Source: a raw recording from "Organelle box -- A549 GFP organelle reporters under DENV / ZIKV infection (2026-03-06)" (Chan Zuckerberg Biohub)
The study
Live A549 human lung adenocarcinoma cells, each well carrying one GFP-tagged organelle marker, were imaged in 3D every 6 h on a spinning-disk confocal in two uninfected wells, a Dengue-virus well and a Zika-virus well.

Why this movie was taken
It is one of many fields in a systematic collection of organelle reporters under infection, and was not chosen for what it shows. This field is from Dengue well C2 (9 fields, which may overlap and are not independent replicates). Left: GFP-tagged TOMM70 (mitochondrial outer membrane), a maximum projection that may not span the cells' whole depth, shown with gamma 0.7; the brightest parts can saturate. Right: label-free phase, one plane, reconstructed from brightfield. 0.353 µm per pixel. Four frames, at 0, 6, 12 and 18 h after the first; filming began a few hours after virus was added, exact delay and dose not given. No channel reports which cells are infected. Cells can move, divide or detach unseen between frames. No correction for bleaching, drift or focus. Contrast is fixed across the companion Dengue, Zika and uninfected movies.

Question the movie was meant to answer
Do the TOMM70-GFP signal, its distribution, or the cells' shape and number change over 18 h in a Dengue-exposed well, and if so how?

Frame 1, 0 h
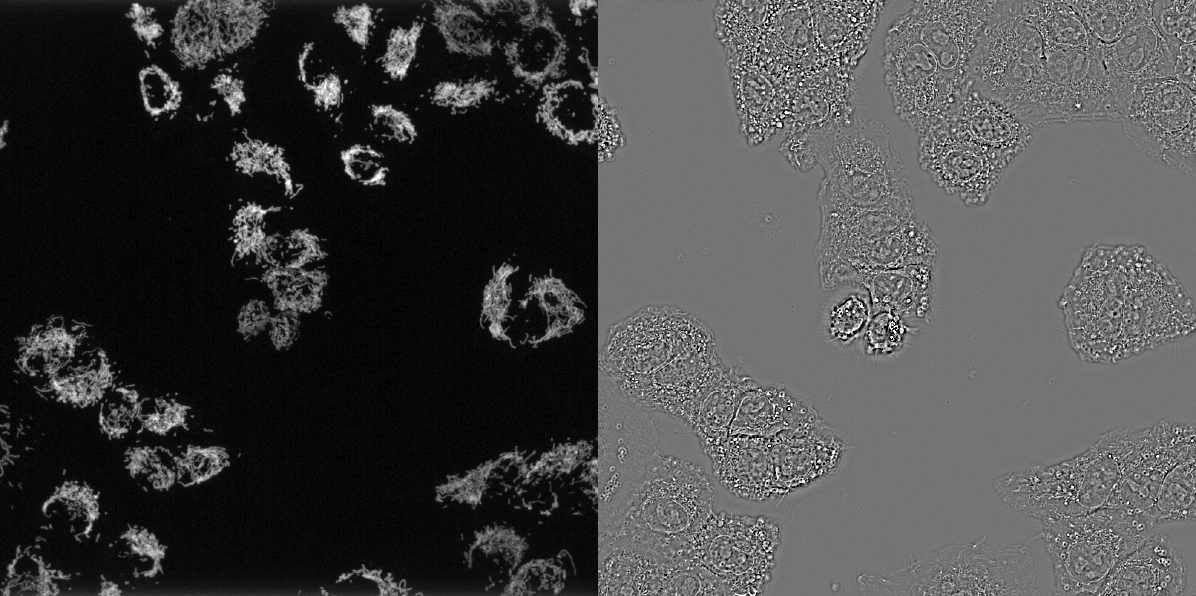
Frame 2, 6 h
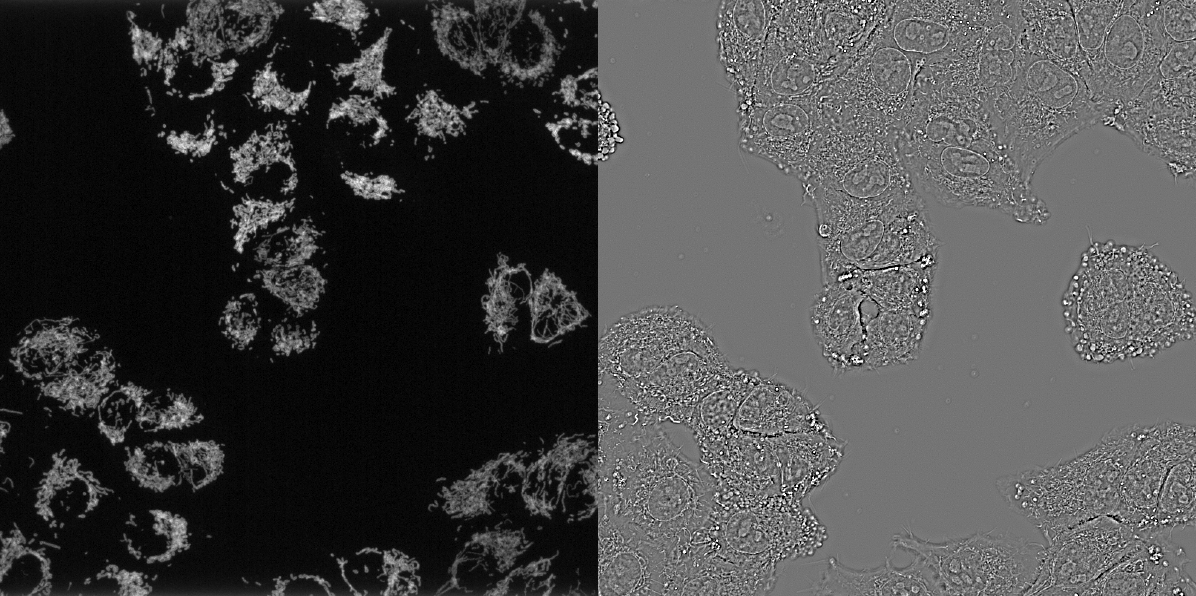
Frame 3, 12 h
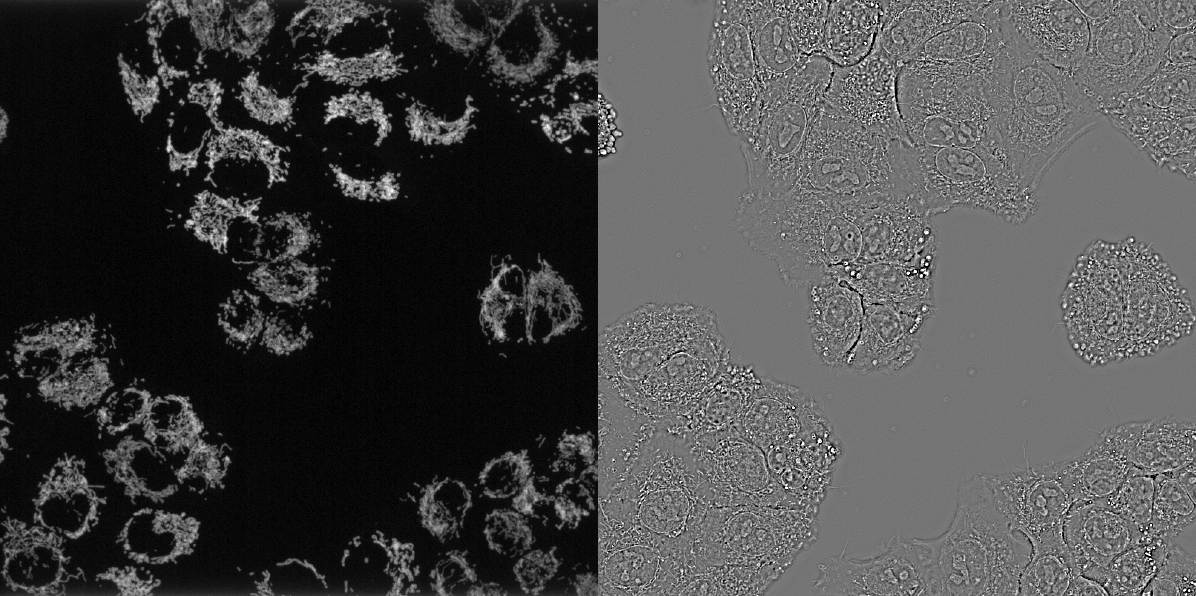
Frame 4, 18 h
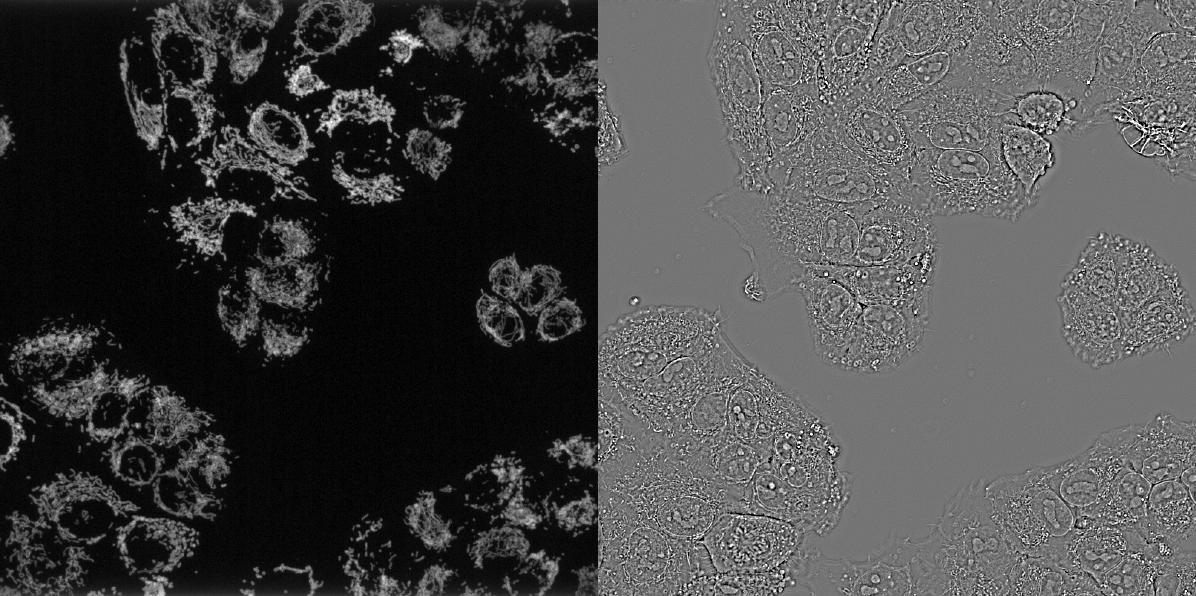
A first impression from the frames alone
A marginal cell balloons with large clear compartments while its mitochondria become short and clumped. Seen: between 12 and 18 h one edge cell gained clear compartments separated by thin strands, and its TOMM70-marked mitochondria are short and crowded. The notes report similar cells in other fields of this Dengue well at this time and none in the uninfected fields compared. Known: flavivirus infection remodels ER, and paraptosis-like vacuolation of ER has been described in flavivirus-infected cells. Inference: swollen ER, swollen endosomes or surface blisters are all possible, and one infected cell among many uninfected ones would look like this. All cases come from one well, with no infection marker.

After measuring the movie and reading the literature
Clear bubble-like compartments appear in some virus-exposed cells
Between 12 and 18 hours of filming, one cell at the edge of a Dengue-exposed sheet gained large clear compartments without mitochondria; a few cells in other virus-exposed fields look somewhat alike, but only one uninfected field was compared, and neither infection nor the nature of the compartments was tested.

First, what could not be tested: more than one uninfected field (limit), viral antigen, compartment membrane, depth, and minutes-scale timing. The infection reading therefore has no direct test.

What is seen: at 18 h one cell on the right margin of the upper sheet carries a fan of clear compartments, about 17 x 11 um, with thin walls and a smooth outer arc, absent at 0, 6 and 12 h. Region phase rms rises from 30 to 51 and strongly contrasted pixels from 0.9% to 8.7%. No mitochondria are resolved inside.

The mitochondrial half fails as a change. They are short at 18 h (13.6 skeleton ends per 100 px, field 9.7) but equally so at 6 h (13.9), before any compartment; 0 h was 5.0 and 12 h 9.8. Object length rises from 6 to 18 h. The box may contain several cells. In three clear-compartment cells of other Dengue fields, mitochondria are ordinary (6.3-8.7).

Recurrence, by eye: 4 cells in 3 of 4 Dengue fields counting this one, 1 weaker cell in 1 of 1 Zika field, 0 in 1 of 1 uninfected field, all at 18 h. With 4 of 6 fields positive, a single uninfected field would be negative by chance one time in three, and the Dengue fields share a well. The automatic detectors failed on the known case and the gallery was only partly blind. The cases also differ: bubbles in DENV_0, crescents round compacted cells in DENV_3 and ZIKV_3, a septate fan here.

Could processing produce it? Phase is one reconstructed plane, so it cannot tell inside from above, below or outside, and reconstruction may exaggerate wall contrast; a new, local, sharp structure is unlikely to be artefact alone. GFP is a maximum projection: it would show mitochondria at any included depth, but may miss depths. Six-hour spacing hides growth, division and cell replacement.

Explanation: intracellular vacuoles or separated cytoplasm 0.45, packed surface blisters 0.25, extracellular pockets from contraction 0.2, mitotic blebs 0.05, artefact 0.05. Against the leader are a 2-3 um outward bulge and compartment GFP near medium. Infection as cause: 0.25, inference only.

Nearest known: ER-derived vacuoles in Zika-infected cells, in the review PMC6971992, and vacuolated Dengue-infected glioblastoma cells in PMC10476378. What is left is one clear example and a few unlike ones in Dengue-exposed A549 cells. A count over all 16 uninfected fields and antigen staining of these cells would decide whether it matters.

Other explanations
For compartment type (with 0.45 above, adding to 1): (1) surface blisters/blebs packed side by side, 0.25. For: smooth convex arc, outward bulge, GFP near medium. Against: radial flat septa, mostly old footprint. (2) Extracellular pockets between a contracting cell and neighbours or under a lifted edge, bridged by retraction fibres, 0.2. For: DENV_3 and ZIKV_3 cases are crescents round a compacted cell; thick strands radiate in the main case; two compact cells nearby at 18 h. Against: closed outer arc. May fit those other cases better than vacuoles. (3) Mitotic-exit blebs, 0.05. For: divisions are common and the compact neighbours may be daughters. Against: an interphase-looking nucleus with nucleoli adjoins the fan, though assigning it to this cell is not certain. (4) Optical or reconstruction artefact, 0.05. Against: local, sharp, new; walls may be exaggerated by reconstruction and fixed contrast. For cause: spontaneous death, culture or light stress unrelated to virus, 0.75 together with undetermined causes.

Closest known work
Nearest opened: PMC6971992 (passages), a review stating that time-lapse and electron microscopy showed extensive ER-derived vacuoles and paraptosis-like death in Zika-infected cells, citing Monel 2017 (PMC5470047, not openable). Same: clear vacuoles in flavivirus-exposed cells followed over time. Differs: Zika, infection and ER origin established. PMC10476378 (passages): Dengue-3 in U251 glioblastoma, vacuolized cells and hypertrophic ER for one strain, read by its authors as suggestive of apoptosis. Same: Dengue and vacuolated cells. Differs: fixed glioblastoma, infection shown. PMC7508361 (passages): vacuolization in Zika-infected myoblasts at 48 h, caspase-independent. PMC8121593 (abstract only): vacuolized monocytic phagocytes in Dengue-exposed blood. PMC9267113 (abstract only): vacuolation in A549 given jaspine B, so A549 can vacuolate without virus. Left as new: only an unassigned example in a Dengue-exposed A549 well with a mitochondrial label.

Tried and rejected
Three automatic compartment detectors failed on the known positive in the main movie, so none supports the absence in the uninfected field; that rests on viewing all four frames. The 60-crop shuffled gallery was not truly blind: I had seen the frames, 36 of 60 crops were 18 h, 6 h was not sampled, only 10 crops were uninfected, and crops of one cell recur. One of its picks (crop 56, ZIKV_3) looked like an ordinary neighbouring cell or nucleus when enlarged and was dropped; crop 57 (DENV_0, dark perinuclear cluster) is a different appearance and is not counted. Total cells per field were not counted, so no rate per cell is given. Whole-field skeleton ends from 0 to 18 h: DENV_7 8.7 to 9.7, DENV_5 7.9 to 8.4, DENV_0 7.4 to 7.4, DENV_3 7.7 to 8.3, ZIKV_3 7.7 to 9.7, uninfected 8.7 to 7.6; small, crowding-dependent, one uninfected field, not used as evidence.

